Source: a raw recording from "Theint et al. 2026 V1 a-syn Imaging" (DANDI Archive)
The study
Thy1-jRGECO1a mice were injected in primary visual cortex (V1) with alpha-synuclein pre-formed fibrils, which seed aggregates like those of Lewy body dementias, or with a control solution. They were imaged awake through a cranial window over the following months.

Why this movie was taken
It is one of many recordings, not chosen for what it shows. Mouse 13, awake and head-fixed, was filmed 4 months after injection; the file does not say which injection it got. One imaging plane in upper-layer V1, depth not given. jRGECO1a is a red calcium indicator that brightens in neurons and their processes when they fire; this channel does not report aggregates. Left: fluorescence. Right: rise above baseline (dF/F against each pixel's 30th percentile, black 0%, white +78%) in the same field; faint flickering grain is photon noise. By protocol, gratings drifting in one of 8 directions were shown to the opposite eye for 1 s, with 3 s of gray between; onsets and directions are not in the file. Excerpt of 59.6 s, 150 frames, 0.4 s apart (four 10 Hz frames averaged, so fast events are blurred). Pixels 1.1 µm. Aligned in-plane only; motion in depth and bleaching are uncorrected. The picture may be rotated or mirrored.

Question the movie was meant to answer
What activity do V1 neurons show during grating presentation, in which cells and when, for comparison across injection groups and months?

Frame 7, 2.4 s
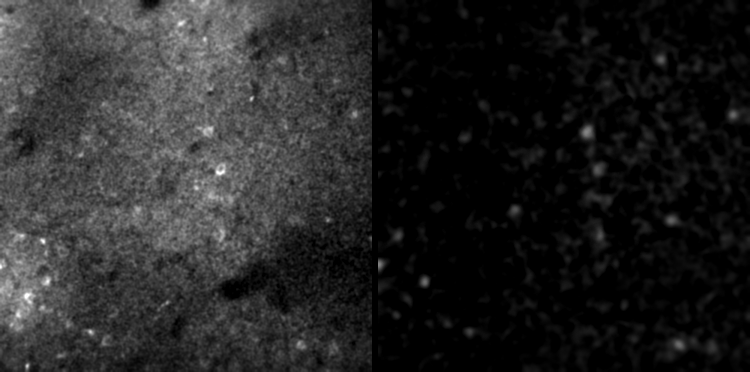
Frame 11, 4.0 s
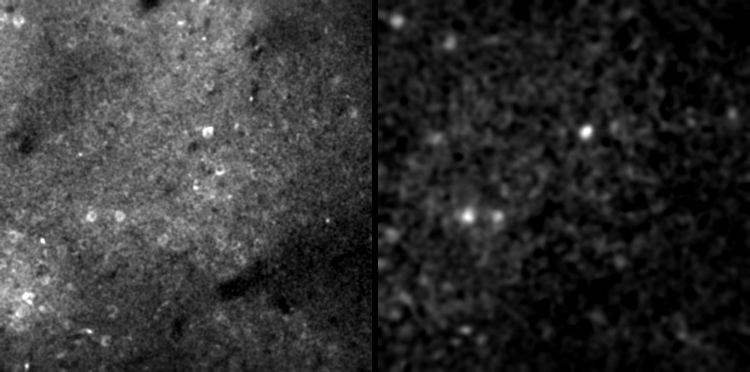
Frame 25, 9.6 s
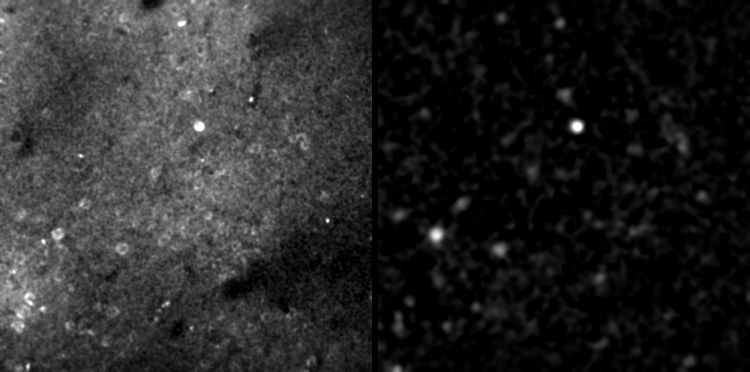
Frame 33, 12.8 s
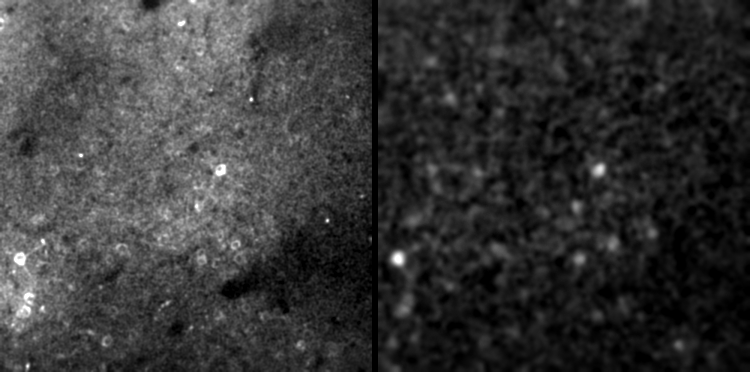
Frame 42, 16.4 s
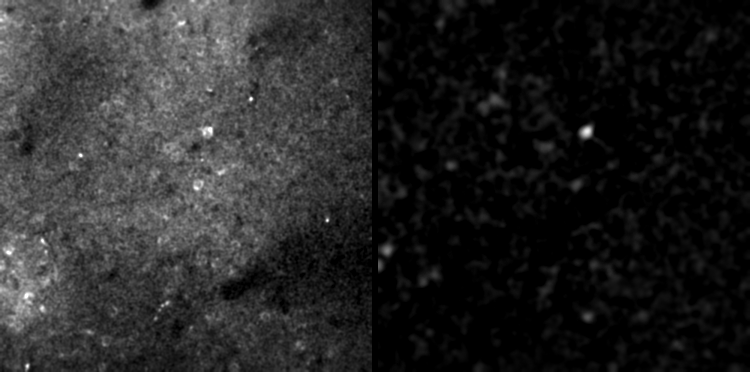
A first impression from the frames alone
Field-wide calcium lows cluster at one phase of the 4 s cycle. Seen: lows at 10.0, 14.4, 18.4, 30.4, 34.0, 42.4, 46.4, 50.4 and 54.0 s all fall about 2.0-2.4 s modulo 4 s, and the left-sided low at 38.0-38.4 s fits too. Notes 7 and 8 judged the lows irregular because of 23.2 and 28.4 s, but these are the exceptions. The low at 2.4 s has the same phase, although depth motion confounds it. The lows often come within about 1 s of a rise near 1.2-1.6 s modulo 4 s, and some drops take one step. Inference: this may be post-stimulus suppression or withdrawal of shared input at a fixed time in each trial, and its depth could be a useful circuit measure.

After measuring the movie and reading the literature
Cortical glow dips once per visual trial
In a mouse watching gratings that came every four seconds, the diffuse calcium glow of the whole imaged field tended to dip at one point of each cycle, most likely as part of the ordinary stimulus-locked response; whether it was truly suppressed below its pre-stimulus level could not be shown.

The tests that would settle the cause could not be run: there is no stimulus log, gray-only clip or running and pupil record. The test for suppression that could be run failed in this clip.

Neurons in primary visual cortex sit in a mesh of axons and dendrites whose summed calcium glow reports activity arriving from many cells. The first reader suggested that this glow sinks at one phase of the 4 s grating cycle and that this may be suppression after each stimulus.

The timing claim holds, with corrections. The diffuse signal has sharp lines at 0.25 and 0.50 Hz, and folding at 4.0 s explains 26% of its variance against 2-9% for other periods. With the low phase chosen on other cycles, the low lies below the rest of its cycle in 11 of 15 (p = 0.018). It spans all nine tiles. But 14.4 s is not a low, several real lows are off-phase, and the lows counted as events cluster only weakly. It is a tendency, not a clock.

Instrument causes are unlikely. The change scales with local brightness, unlike screen leak; stable spots do not follow it, unlike gain. The cycle survives removal of motion and sharpness terms, though the low shrinks from -0.044 to -0.027. Sharpness itself follows the cycle in two clips, so evoked movement may contribute. Averaging four frames blurs timing but cannot create a 4 s cycle.

The cycle appears in 6 of 6 clips from three mice, as expected if every mouse sees gratings every 4 s. In mouse 13, event onsets cluster at nearly the same session phase in 3 of 3 sessions. Stimulus times remain inferred.

Suppression is not shown. Aligning on the onset peak gave a trough below the pre-peak level in 14 of 15 cycles, but those windows were chosen after seeing the data. With held-out alignment this falls to 7 of 14, because the cycle has two humps, near 1.2 and 3.6 s. The low may be just the gap between them. Mouse 13 at 1 month does pass (13 of 14, p = 0.0006); its other 4-month session does not.

The kind of event is known. Visual stimulation in Thy1-GCaMP6s mice gives calcium activation and depression of similar size (PMC11002944), and flashed gratings in awake V1 give early response, transient decrease and late response (PMC4537103). What is left is a field-wide jRGECO1a example within short grating cycles. The source paper could not be opened. Nothing here bears on alpha-synuclein.

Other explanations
1. No suppression: a two-humped response, with a second OFF, late or anticipatory rise, and the low is simply the gap (about 50%). For: peaks at both 1.2 and 3.6 s, a 0.5 Hz line, and the failed held-out undershoot. Against: the 1-month clip has an undershoot with one hump.

2. Stimulus-evoked arousal, blink, pupil or running shaping the trough (about 30% as a contributor, not exclusive). For: frame sharpness follows the 4 s cycle in both 4-month mouse-13 clips (p 0.006 and 0.022), though active cells alter this measure too. Not testable here.

3. Depth or in-plane motion as main cause (about 8%). For: motion and sharpness terms explain 26% of the trace and shrink the low from -0.044 to -0.027. Against: the cycle remains (21%, p < 0.001); the sharpest 75% of frames keep the low (-0.045); template match in lows equals mid-level frames (0.794 against 0.800).

4. Laser or detector gain (about 2%). Stable spots did not scale with the trace (slope 0.22 ± 0.14, against 1.01 in their surround). In 698 at 6 months this test was anomalous (-0.76).

5. Screen-light leak (about 3%). A leak adds equal counts everywhere; the slope rose from 40 in dark to 287 in bright pixels.

6. Blood volume (about 5%). Drops of 7-13% in 0.4 s look too fast (inference).

7. Averaging, projection or excerpting (about 2%). One plane, no projection. Four-frame averaging makes a cycle exactly 10 frames, which sharpens a 4 s line but cannot make one; it blurs timing to 0.4 s. The left panel, not the percentile-baselined right panel, was measured. The 15-cycle excerpt limits power.

8. Chance for the cycle (below 1%).

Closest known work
Nearest: PMC11002944 (Suematsu 2024), opened in passages. Same: Thy1 calcium-indicator mice, visual cortex; visual stimulation evoked transient activation and depression of similar size in 5 of 5 mice. Depression remained after haemodynamic correction, a test described for microstimulation. Differs: 10 s of 10 Hz LED blinking, widefield imaging for the visual condition, green indicator, no grating trials. Left as new: only a field-wide jRGECO1a example within 4 s grating cycles.

PMC4537103 (Funayama 2015), opened. Same: awake mouse V1; early response, transient decrease, then late response at 0.4-2 s, described as V1-wide. Differs: flashes under 0.2 s (longer ones gave no evident late LFP), patch, LFP and dye recordings, no neuropil.

PMC5519560 (2017 neuropil study), opened in passages. Same: L2/3 neuropil responds reliably to moving gratings and fluctuates coherently across the field. Differs: 0.5-0.6 s gratings with 1.5 s gaps; no post-stimulus dip found in the passages read.

PMC8018737, opened in passages: stimulus-locked 5 Hz membrane oscillations lasting 0.5-1 s past offset in experienced mice; too fast to see at 0.4 s sampling.

PMC5429040, opened in passages: lasting effects of flash pairing, not a per-trial dip.

PMC8643497, opened in passages: an alpha-synuclein calcium study; the searched words found no neuropil dip and no grating.

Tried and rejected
- My own undershoot result (14 of 15 cycles) did not survive held-out choice of peak in the main clip: 7 of 14, 7 of 14 and 8 of 14 for three reference windows, p 0.36-0.54.
- Held-out undershoot elsewhere: 783 fails (10 of 15, p 0.12-0.49). 408 and 698 at 4 months give mixed results that depend on reference window and alignment (408: 11 of 14, p = 0.011 by event onsets, but 8 of 14, p = 0.81 by neuropil peak; 698: 12 of 15, p = 0.018 and 11 of 15, p = 0.030, with other windows null); their event-onset peaks are not significant. 698 at 6 months fails. No correction for these many comparisons.
- Clustering of lows as point events: weak in the main clip (interval-shuffle p = 0.29), p < 0.05 in two of six clips.
- Light leak, gain and motion as full causes: not supported.
- A common phase for all mice in session time: not found; mouse 13 peaks near 1.3-2.1 s, the others near 0.2-0.8 s, so no cross-mouse latency is claimed.
- Response size predicting trough depth: no relation found.
- Peak-to-trough delays of 1.4-2.0 s across clips are partly expected of any single rise and fall in 4 s.

